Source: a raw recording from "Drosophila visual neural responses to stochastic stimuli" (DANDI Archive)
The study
The authors altered ion channel expression in single cell types of the fly motion-detection circuit, to ask how the timing of excitatory and inhibitory inputs sets the speed tuning of motion detection. T4 cells (light edges) receive excitation from Mi1 and Tm3 and inhibition from Mi4 and CT1.

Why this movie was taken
It is one of many recordings of Mi1 neurons in control and manipulated flies during visual stimulation; nobody chose it for what it shows. This living female fly has RNAi against the sodium channel para in Mi1. One panel shows two-photon fluorescence (930 nm excitation) of GCaMP6f in Mi1, brighter when calcium rises, in the optic lobe. The clip is raw frames 363-1142 of 11577, 4 averaged per frame: 195 frames, about 0.31 s apart, 0 to 59.69 s, using the stated 13 Hz (the series header says 3 Hz, taken to be an error). The stimulus shown and its times are not stored. Stripes or uniform flicker are probably stray stimulus light. Frames appear already motion-corrected, so black margins and jumps are possible. 1 px smoothing, fixed contrast, gamma 0.9, enlarged 2x; orientation uncertain, scale not recorded. No bleaching correction.

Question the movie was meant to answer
Does Mi1 calcium fluorescence change during the visual session in this para RNAi fly, and if so where, when and with what time course?

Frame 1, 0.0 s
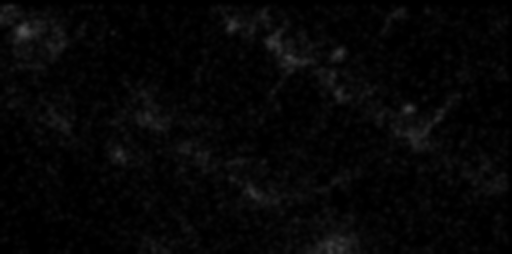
Mi1 neurons are columnar cells of the fly medulla, about one per point in visual space, and at this moment most of them appear to be at low calcium. From other work, the lamina neuron L1 hyperpolarises when light increases and releases less glutamate, which inhibits Mi1 through chloride channels. Mi1 therefore depolarises to brightening, calcium enters through voltage-gated channels, and its terminals release acetylcholine onto T4 dendrites in the deep medulla. Each Mi1 also arborises in more distal layers.

Mi1 signals largely with graded voltage, but the sodium channel Para could amplify or sharpen its depolarisations. Knocking para down by RNAi asks whether that boost shapes the size and timing of the excitation T4 receives. GCaMP6f reports the calcium that follows voltage, with its own delay, so it cannot show the voltage itself.

GCaMP6f is dim throughout, with patches falling into two loose rows joined by little visible neurite. These rows are probably arbors in two medulla layers cut obliquely, though which is distal cannot be told. A few compact varicosities and a thin neurite stand out slightly, which could reflect higher resting calcium or simply more indicator. One frame cannot separate rest from weak activity, nor show what knockdown has changed.

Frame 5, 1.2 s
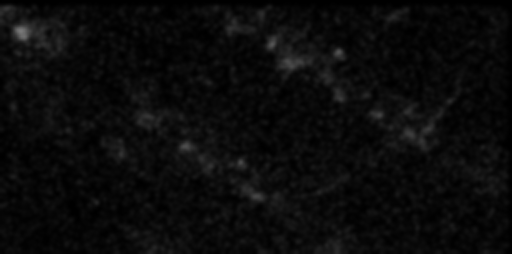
Mi1 neurons across several columns give one brief, nearly synchronous calcium transient. GCaMP6f is rising in both arbor rows by 0.3 s, peaks near 0.6 s, loses half of its gain in about a quarter of a second and is close to its starting level now. A faint, even glow also appears over the empty tissue at 0.3 s and is still there at 1.2 s. Most varicosities gain far more than this glow adds, so the transient itself is calcium; the glow is probably stray light from a brightened stimulus screen.

A wide brightening would explain the shared timing, because it would relieve L1 inhibition of many columns at once. Calcium falls while the glow persists, so the response is transient even if the light is sustained. In Mi1 cells without this manipulation, calcium likewise peaks at a light step and decays to a plateau within 2 s [PMC6845231].

A thin neurite running from one row toward the other also brightens, supporting the idea that the rows are two arbor layers of the same cells. The varicosity at the far edge peaks later, near 0.9 s, so not every process follows this time course.

Para RNAi has therefore not abolished Mi1 calcium signals; whether it shrinks or slows them needs controls.

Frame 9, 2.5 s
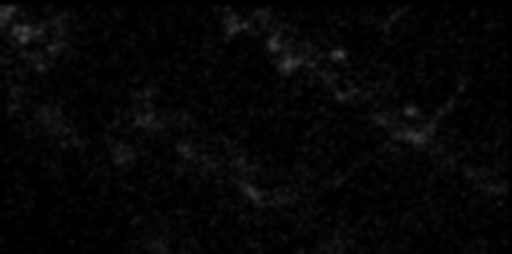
Mi1 neurons stay quiet after their shared transient, with no second rise in either arbor row. The even glow over the tissue ends between 2.2 and 2.5 s, about two seconds after it began, and no arbor brightens as it goes. If the glow is stray stimulus light, these cells answered its start and not its end, as expected of ON cells.

The varicosity at the far edge, which peaked about 0.3 s after the others, has fallen to near rest by about 2.2 s. It loses half of its gain in roughly half a second, about twice as slowly as most arbors. Its column may have brightened later or more gradually, or it may carry a larger calcium load; slight tissue movement is also possible, since its outline changes as it fades.

The remaining small decline in the arbors includes the loss of the glow, so little of it need be calcium clearance. A broad, soft-edged patch beyond the row away from the junction neurite dims over the same seconds without any transient, so slow tissue drift is probably under way.

Without controls, the late varicosity cannot be credited to para loss.

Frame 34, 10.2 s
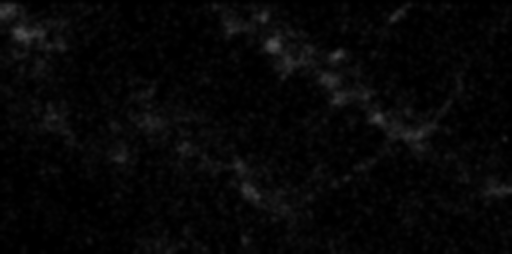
Mi1 neurons give no second shared calcium transient across these eight seconds, and both arbor rows stay near their resting GCaMP6f level. The quiet is continuous, with not even a brief response between the views.

Small local changes do occur in the row with the brighter varicosities. One varicosity beside the neurite junction fades by about 7.7 s, while swellings further along the row gradually become clearer, two of them standing out by 10.2 s. The thin neurite between the rows also becomes easier to trace late on. Because structures lose or gain outline as well as brightness, and neighbours change in opposite directions, slow tissue drift through the focal plane is the likelier cause. Weak calcium differences between columns remain possible, since each Mi1 samples its own point in space.

The low level suggests little shared ON drive, but neither the stimulus nor an effect of para loss can be inferred from it.

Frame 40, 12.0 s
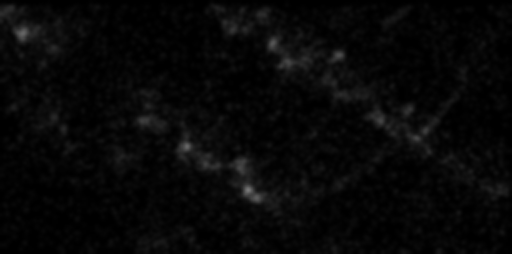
Mi1 arbors in the row away from the neurite junction gain GCaMP6f signal, while those in the row at the junction show no matching rise. Two varicosities and the processes between them strengthen slowly from about 11.1 s, then step up more clearly between 11.7 and 12.0 s. The dark background does not rise with them, which argues against stray light.

This could be calcium entering a few neighbouring columns whose part of visual space has brightened, or one layer of arbors responding more than the other. Its gradual start and restriction to one row differ from the first shared transient, which peaked within about 0.6 s in both rows.

Tissue drift is a strong alternative for the slow part, because these varicosities sharpen as they brighten and the junction and its thin neurite change outline. The last step fits a calcium rise better, but it is a single frame, so it needs a later decay to confirm it. Neither its cause nor any effect of para loss can be assigned.

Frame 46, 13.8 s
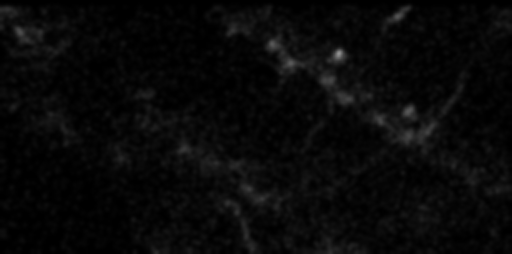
Mi1 neurons in neighbouring columns give a strong calcium transient in sequence, confirming that the step at 12.0 s was a real onset. The row away from the junction leads, rising sharply by 12.3 s and peaking near 12.6 s as the junction row joins. That row peaks near 12.9 s, when its junction neurite and two round varicosities light up; the outer one of these is last to peak, near 13.2 s. Most arbors approach rest by 13.8 s.

The arbors keep their positions while distant patches stay dim, so drift or stray light cannot explain this. A 0.3 s lag is too long for voltage to spread along one small cell. It therefore probably reflects local brightening, perhaps a moving edge, reaching different columns in turn, although slower calcium build-up in one layer remains possible.

A thin process beyond the leading row appears at 13.8 s, as the soft-edged patch near it also begins to return. The two had no share in the transient, so slight tissue drift is the likelier reason. Large signals persist despite para RNAi, but their size and timing still need controls.

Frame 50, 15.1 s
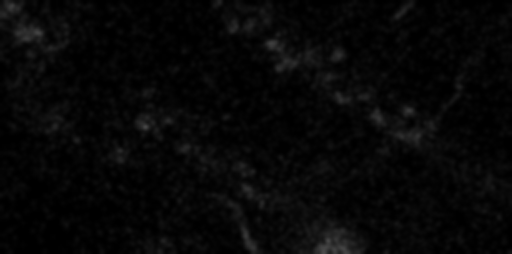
Mi1 arbors in the junction row finish recovering from their transient, and no new shared response follows. The two round varicosities, among the last to respond, lose much of their GCaMP6f signal by 14.2 s and then level off, a fast-then-slow decline expected as calcium is cleared and indicator unbinds. Fine processes between them change outline from frame to frame, so some of the dimming is probably tissue movement.

Beyond the row that led, the broad, soft-edged patch that dimmed in the first seconds is back by 14.2 s and stays through 15.1 s, while the arbors nearest it stay faint. Being much larger than a varicosity and without a clear decay, it is more likely a structure entering the focal plane, perhaps a cell body or an out-of-focus arbor, than a brief calcium response, though a slow local rise remains possible. The thin process near it also persists at a steady level without a transient, as a neurite brought into the same plane would.

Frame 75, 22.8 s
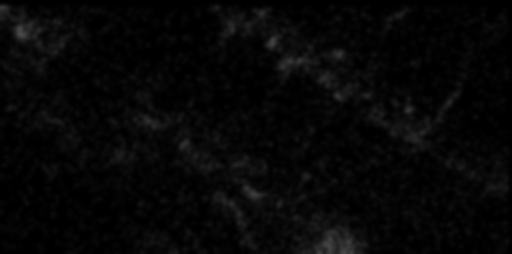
Mi1 neurons return to quiet, with no shared calcium transient in either arbor row at any moment in these eight seconds, brief or sustained.

One compact varicosity in the junction row looks brighter from about 19 to 21.5 s and then dims, while its neighbours barely change. The junction neurite and the thin process beyond the other row also gain and lose outline out of step with each other. Small tissue movements through the focal plane probably explain most of this, although weak calcium fluctuation in single columns is possible.

The broad, soft-edged patch persists at a similar level throughout. That further weakens a brief calcium response as its cause and fits a labelled structure, perhaps a cell body, that came into focus. The quiet probably reflects little ON drive, and says nothing about para loss without controls.

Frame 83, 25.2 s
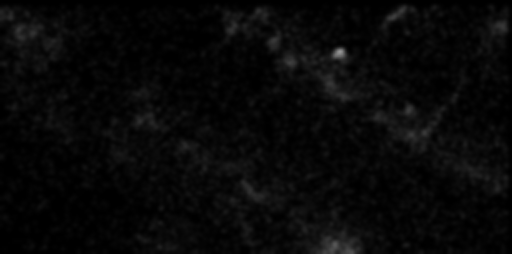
Mi1 neurons stay quiet for about two seconds, and then a few processes in and beyond the junction row probably begin a new calcium transient. Between 24.9 and 25.2 s, one varicosity on the outer side of that row, dimly visible in the same place throughout, jumps in GCaMP6f signal. A short neurite segment and a patch at the far edge on the same side also brighten, and the processes beside the varicosity gain slightly. The other row does not rise, and the background stays dark, so stray light is unlikely.

Calcium entering a few columns whose part of visual space has just brightened would explain this, as would a focal shift, since the thin process beyond the other row has been fading. A later decay is needed to decide.

If the rise is real, this side now leads, whereas the other row led near 12 s. That would weaken slow build-up in one layer as the cause of the earlier lag.

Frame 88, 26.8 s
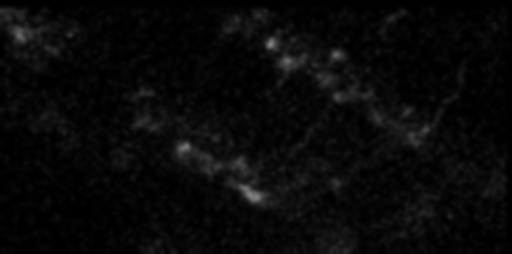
Mi1 neurons across many columns give a strong calcium transient, confirming that the step at 25.2 s was its onset. GCaMP6f surges first at the far end of the junction neurite, the outer varicosity and the short neurite segment, all on the junction row's outer side. That row then lights up almost together, within about 0.2 s from end to end, before the other row catches up about 0.2-0.3 s later. The other row stays bright to 26.2 s, and its two largest varicosities are still fading at 26.8 s.

The response thus passes mainly across the rows, in close to the reverse of the order near 12 s. A fixed slow layer is therefore unlikely; an edge crossing visual space in the opposite direction fits better, though the stimulus is unknown.

Several thin neurites light up between the rows, one reaching the other row, which strengthens the idea that both are arbor layers of the same cells. The broad patch and the thin process beyond the other row sink from 25.8 s while the arbors there are bright, so they are going out of focus. A distant patch brightens slightly at the end, possibly a later column. Para knockdown leaves large, fast transients; any change in them needs controls.

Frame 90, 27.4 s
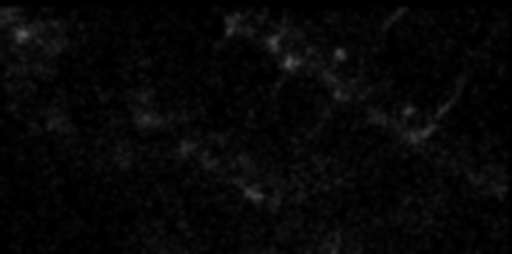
Mi1 neurons recover from their shared transient, as falling drive, calcium clearance and indicator unbinding together bring GCaMP6f down. The other row, which peaked last, now falls fastest. Its two large varicosities lose much of their signal by 27.1 s and are faint at 27.4 s, a little over a second after that row reached its peak. The junction row had already declined and fades less, with its varicosities still visible above the processes between them.

The neurite between the rows almost disappears as the arbors dim, so its earlier brightness was probably calcium in a connecting process. The tissue is also drifting: the broad patch and the thin process beyond the other row have nearly gone, although neither took part in the transient, and the junction neurite looks smoother and clearer by 27.4 s while the arbors around it fade.

The distant patch dims too, without a larger rise, so any later column there responded only weakly. The quick recovery shows that calcium does not linger in these para RNAi cells, but whether its decay is altered needs controls.

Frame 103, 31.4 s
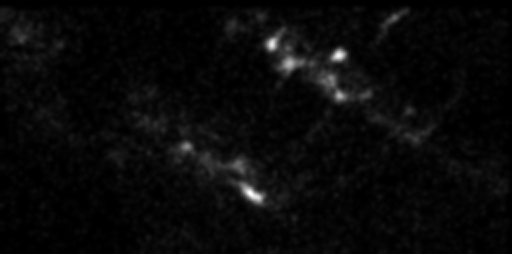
Mi1 neurons stay near rest for over three seconds, then a subset of columns probably begins another strong calcium transient. Both arbor rows are still dim at 31.1 s. By 31.4 s GCaMP6f has surged in several varicosities of the junction row, the outer varicosity and nearby neurite segment, and an elongated varicosity with its neighbours in the other row. The two rows therefore start within 0.3 s of each other, with no clear leader, unlike the previous two transients.

The junction and its neurite do not rise, and neither does the distant patch, so the calcium entry is local rather than stray light. A focal shift is unlikely to brighten so many separate varicosities at once, though a later decay would settle it.

A faint neurite runs from the active part of the junction row toward the active part of the other, which supports the two being arbor layers of the same cells. Their shared rise fits brightening of part of visual space, or an edge that has reached only these columns so far, but the stimulus is unknown. Recovery has not spared these para RNAi cells' ability to respond strongly again about six seconds after the last peak.

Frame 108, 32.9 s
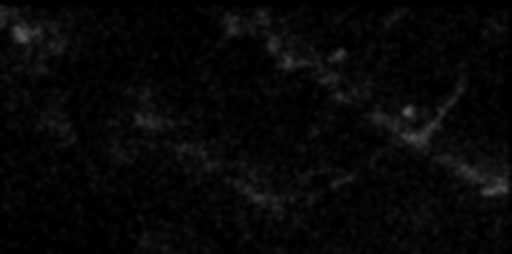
Mi1 neurons in successive columns respond in turn, so the rise at 31.4 s was the leading part of a sweep. The early varicosities of both rows peak at 31.7 s as GCaMP6f spreads toward the junction. The junction, its neurite and adjacent round varicosity are bright by 32.0 s, when the early sites are already fading, and the row's end beyond the junction is strongest at 32.3 s. Most arbors approach rest by 32.9 s.

This activity travels along the junction row, taking about 0.75 s from end to end, whereas near 12 and 25 s it passed mainly across the rows. A fixed delay between columns or layers would give the same order each time, so an edge moving in a new direction, roughly at right angles to the earlier ones, is more likely, though the stimulus is unknown.

Neurites linking the rows light up with the arbors they reach, supporting two layers of shared columns. The distant patch brightens faintly last, possibly a later column. Para RNAi leaves brief, local transients, but any change in timing needs controls.

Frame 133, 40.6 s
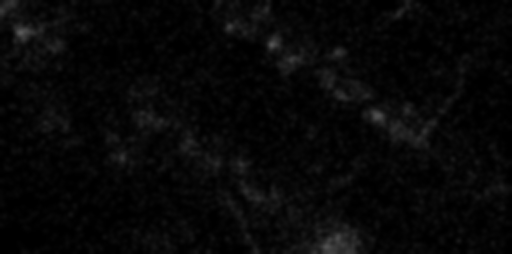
Mi1 neurons finish recovering and then rest. The row's end beyond the junction, last to respond in the sweep, has lost nearly all its extra GCaMP6f signal by 34.2 s, and no shared transient, even a brief one, follows before 40.6 s.

The broad, soft-edged patch and the thin process beyond the other row are absent through 36.9 s, then appear together by 38.2 s. The patch persists to 40.6 s while nearby arbors stay dim. Their joint return, as near 14 s, fits tissue drifting back to a similar depth, with the patch probably a cell body or out-of-focus arbor, better than a calcium response.

At 40.6 s one varicosity in the junction row brightens and processes beside it become clearer. However, the adjacent round varicosity and junction neurite fade, so focal drift is as likely as a new local calcium rise; the next frames must decide. The quiet suggests little shared ON drive and reveals nothing specific about para loss.

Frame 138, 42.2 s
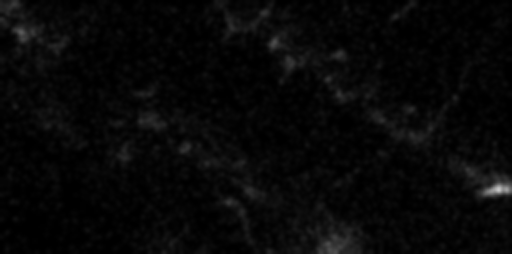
Mi1 neurons rest for just over a second, then those at the row's end beyond the junction probably begin a strong calcium transient. Their arbors are barely detectable through 41.8 s, but by 42.2 s GCaMP6f surges in one elongated process, and the arbor between it and the junction brightens more weakly. The junction, its neurite and the other row do not rise, and the background stays dark, so general stray light is unlikely. A brief shift bringing another process into focus remains possible, because this is a single frame and the brightest part is sharply confined; spread toward the junction and later decay would decide.

This end came last near 32.3 s, so a local ON input may be reaching the columns of the junction row in the opposite order now, though the stimulus is unknown.

The varicosity that brightened at 40.6 s fades by about 41.5 s without recruiting neighbours, so it did not start a shared response; drift or weak local calcium could explain it. The broad patch persists, as expected of a structure rather than a transient.

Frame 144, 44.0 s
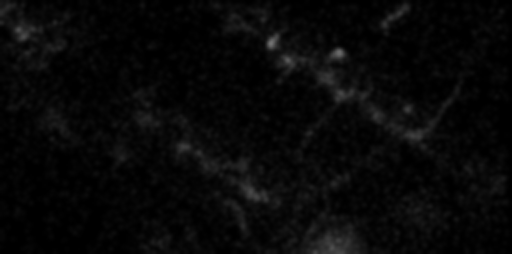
Mi1 neurons in neighbouring columns respond one after another, so the rise at 42.2 s was the front of a sweep rather than a focal shift. GCaMP6f climbs toward the junction by 42.5 s. The junction, its neurite and round varicosity peak at 42.8 s, the middle varicosities at about 43.1 s, and the row's opposite end at 43.4 s. Leading sites are already fading as later ones peak, and nearly all are close to rest by 44.0 s.

The other row is swept in the same direction. A neurite linking the junction region to its near end lights up as that end starts to rise, and a second neurite follows with the middle varicosities. The first neurite and the arbors at its two ends also kept step in the earlier sweeps, which is good evidence that they belong to one column in two layers.

The order largely reverses that near 31.7 s and again runs along the row, unlike the sweeps across the rows near 12 and 25 s. Edges crossing visual space in opposite directions along two axes are therefore likely, though the stimulus is unknown. Para RNAi leaves brief, repeatable, column-by-column responses; their size and speed still need controls.

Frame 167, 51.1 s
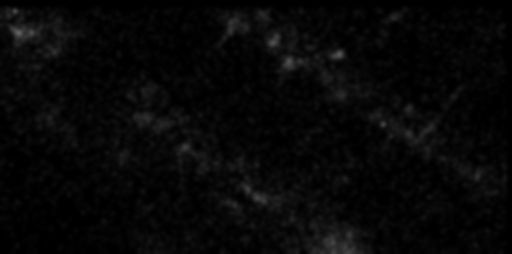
Mi1 neurons complete their recovery from the sweep and then rest, with no shared calcium transient, even a brief one, before 51.1 s. The tail is short: by 45.2 s the outer varicosity and the middle arbors of the junction row, among the later sites to respond, have lost much of their remaining GCaMP6f signal, and the neurite linking them toward the other row has almost vanished. Calcium is therefore probably back near rest within about two seconds of the last peak.

Late changes are small and mixed. By 51.1 s the outer varicosity and the arbor beyond the junction are slightly clearer, while the junction and its neurite fade. Opposite changes in neighbours fit tissue drift better than renewed input, although a weak start at that end cannot be excluded. The broad patch persists, as a structure would.

The rest probably reflects little ON drive; it does not reveal an effect of para loss.

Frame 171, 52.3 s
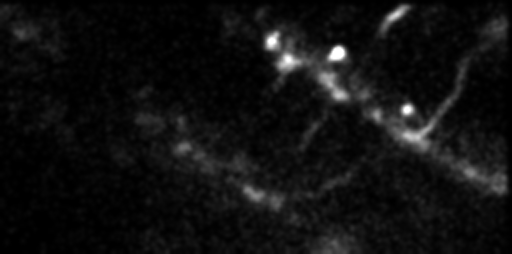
Mi1 neurons respond in another sweep, this time mainly across the rows rather than along them. Arbors in the row away from the junction surge together by 51.4 s and peak near 51.7 s, as the middle and opposite end of the junction row rise. The junction, its neurite, both round varicosities and the short outer neurite segment flare at 52.0 s, while the first row is already fading. At 52.3 s the round varicosities stay bright and the far end of the junction neurite is still gaining GCaMP6f signal.

The order almost exactly repeats that near 12 s and largely reverses that near 25 s, when the outer varicosity and short segment led. Together with the opposed sweeps along the rows near 31 and 43 s, this suggests ON edges moving in four directions, one of them shown twice, though the stimulus is unknown.

The linking neurites light up again. The neurite that ends near the junction keeps step with the arbors at both its ends, so the lag between whole rows probably arises because an oblique plane cuts mostly different columns in each layer, and it does not argue against paired arbors. Para RNAi leaves the response strong; its size and timing need controls.

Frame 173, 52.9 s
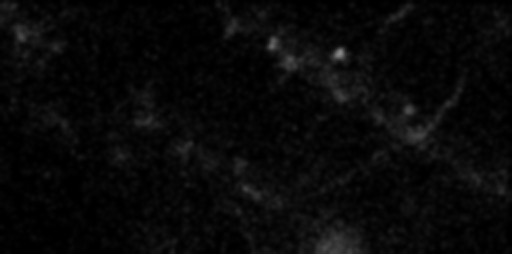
Mi1 neurons end this sweep quickly, as excitatory drive probably falls away while calcium is cleared and GCaMP6f unbinds. The junction row loses signal almost together from end to end by 52.6 s and is close to rest at 52.9 s, within about a second of its flare. This shared fall matches its shared rise, supporting an edge that crossed the rows rather than ran along them. The junction neurite's far end, still gaining at 52.3 s, has now faded too.

The outer varicosity remains brightest. It rose about 0.2 s later than most of the row and peaked about a frame later, and it falls to half in a similar time, so its lingering signal needs no slower clearance. Its signal was saturated near the peak, which leaves its true peak unknown.

The linking neurites nearly vanish with the arbors. The broad patch and the distant patches stay at about their earlier levels, as resting structures would. Recovery remains fast despite para RNAi, but only controls could show whether it is altered.

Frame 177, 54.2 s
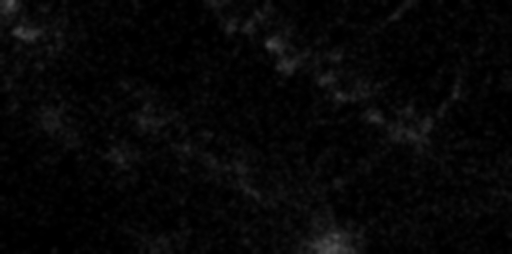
Mi1 neurons complete their recovery from the sweep, with the sites that flared last giving up their remaining calcium. The outer varicosity, still the brightest at 52.9 s, loses GCaMP6f signal in two quick steps and barely stands out by 53.5 s, about 1.5 s after its flare. The round varicosity by the junction follows a similar course. Both then sit below their level before the sweep, as do the junction and several arbors in the other row. A small focal shift probably contributes, since fine processes in the row change outline and the junction neurite thins unevenly; calcium falling slightly below rest, for instance if the scene darkened, is also possible.

The other row stays quiet, and no new shared transient begins. The distant patches hold roughly steady as the arbors fade, which favours resting indicator over late responses there. One at the far corner is brighter at 54.2 s, but a single frame cannot separate calcium from drift. Calcium is cleared within about two seconds under para RNAi, but controls must show whether that is normal.

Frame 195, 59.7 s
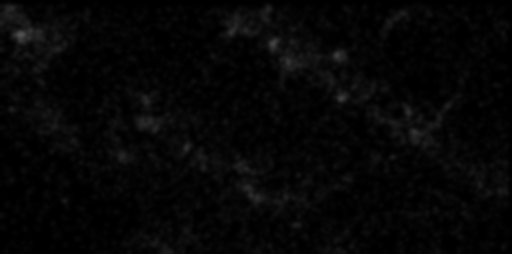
Mi1 neurons rest through the end of the clip, with no shared calcium transient, even a brief one, in either arbor row. What changes is probably the depth of tissue in focus. The broad patch beyond the other row fades from 55.1 s and is gone by about 57 s, while the arbor row nearest it becomes slightly clearer and a faint neurite between the rows can be traced around 56.9 s without any response. Such opposite changes fit drift better than calcium, and the patch's renewed disappearance, as near 27 s, again suggests a cell body or out-of-focus arbor.

The outer varicosity stands out again from about 56 s, but unsteadily and without recruiting neighbours. The far-corner patch shows no clear rise and decay, so its brightening at 54.2 s was not a response.

Over the minute, these para RNAi Mi1 cells gave brief transients, one nearly simultaneous and five passing from column to column, separated by quiet rest. Whether para loss alters them needs controls and stimulus times.

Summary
Mi1 neurons carry ON signals, column by column, from the lamina to T4. From other work, brightening lowers L1's glutamate release, relieving inhibition of Mi1; Mi1 then depolarises, calcium enters and its terminals release acetylcholine. GCaMP6f follows that calcium with a delay.

Mi1 arbors here rested at low calcium, interrupted by six transients. The first, near 0.6 s, was almost synchronous and came as an even glow, probably stray stimulus light, covered the tissue for about two seconds. Calcium had largely fallen by 1.2 s, while the glow lasted, and did not rise when it ended: a transient ON response. The other five passed through the arbors in order. Near 12.6 and 51.7 s activity crossed from the row away from the junction to the junction row; near 25.5 s it crossed the opposite way. Near 31.7 and 42.5 s it ran along the rows, in opposite directions. Edges crossing visual space in four directions would explain these orders, but the stimulus is not recorded. Most sites were close to rest within one to two seconds, and responses left no lasting calcium rise. Slow changes between transients were mostly probable focal drift, which repeatedly brought a likely cell body in and out of view.

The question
Partly answered. Mi1 calcium fluorescence clearly changes in this para RNAi fly. Both arbor rows and their linking neurites brighten near 0.6, 12.3–12.9, 25.2–26.2, 31.4–32.3, 42.2–43.4 and 51.4–52.3 s; every frame between is quiet. Sites typically rise within 0.3–0.6 s, fall to half in about 0.2–0.6 s and approach rest in one to two seconds. The far-edge varicosity responds clearly only to the first event, peaking near 0.9 s. Sampling at 0.31 s, indicator delay and display saturation blur exact kinetics. The control recordings available for comparison have ongoing, irregular activity with no matching isolated events, so the movie cannot show whether para loss alters response size, timing or speed tuning.

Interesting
1. Mi1 columns changed their response order between transients: the order at 51.7 s repeats that at 12.6 s almost exactly, 25.5 s largely reverses it, and 31.7 and 42.5 s are largely reversed copies of each other. This probably reflects edges moving in opposite directions along two axes rather than fixed delays of columns or layers (fairly sure). Map each column's receptive field, then present timed edges in known directions.

2. The neurite running from near the junction, and the arbors at its two ends, rose within about 0.1 s of one another in all five sweeps, so they are probably one Mi1 seen in two layers (fairly sure). Whole rows lag each other probably because the oblique plane cuts mostly different columns in each layer. Label single Mi1 cells sparsely and image both layers quickly, with a structural marker.

3. The first response fell while the probable stray light was still on. In Mi1 without this RNAi, calcium also peaks at a light step and decays to a plateau within 2 s [PMC6845231], so a transient response need not come from para loss. Whether para sets the speed of that decay is open (low confidence from one event). Present timed full-field steps at a higher frame rate in control and para RNAi flies.

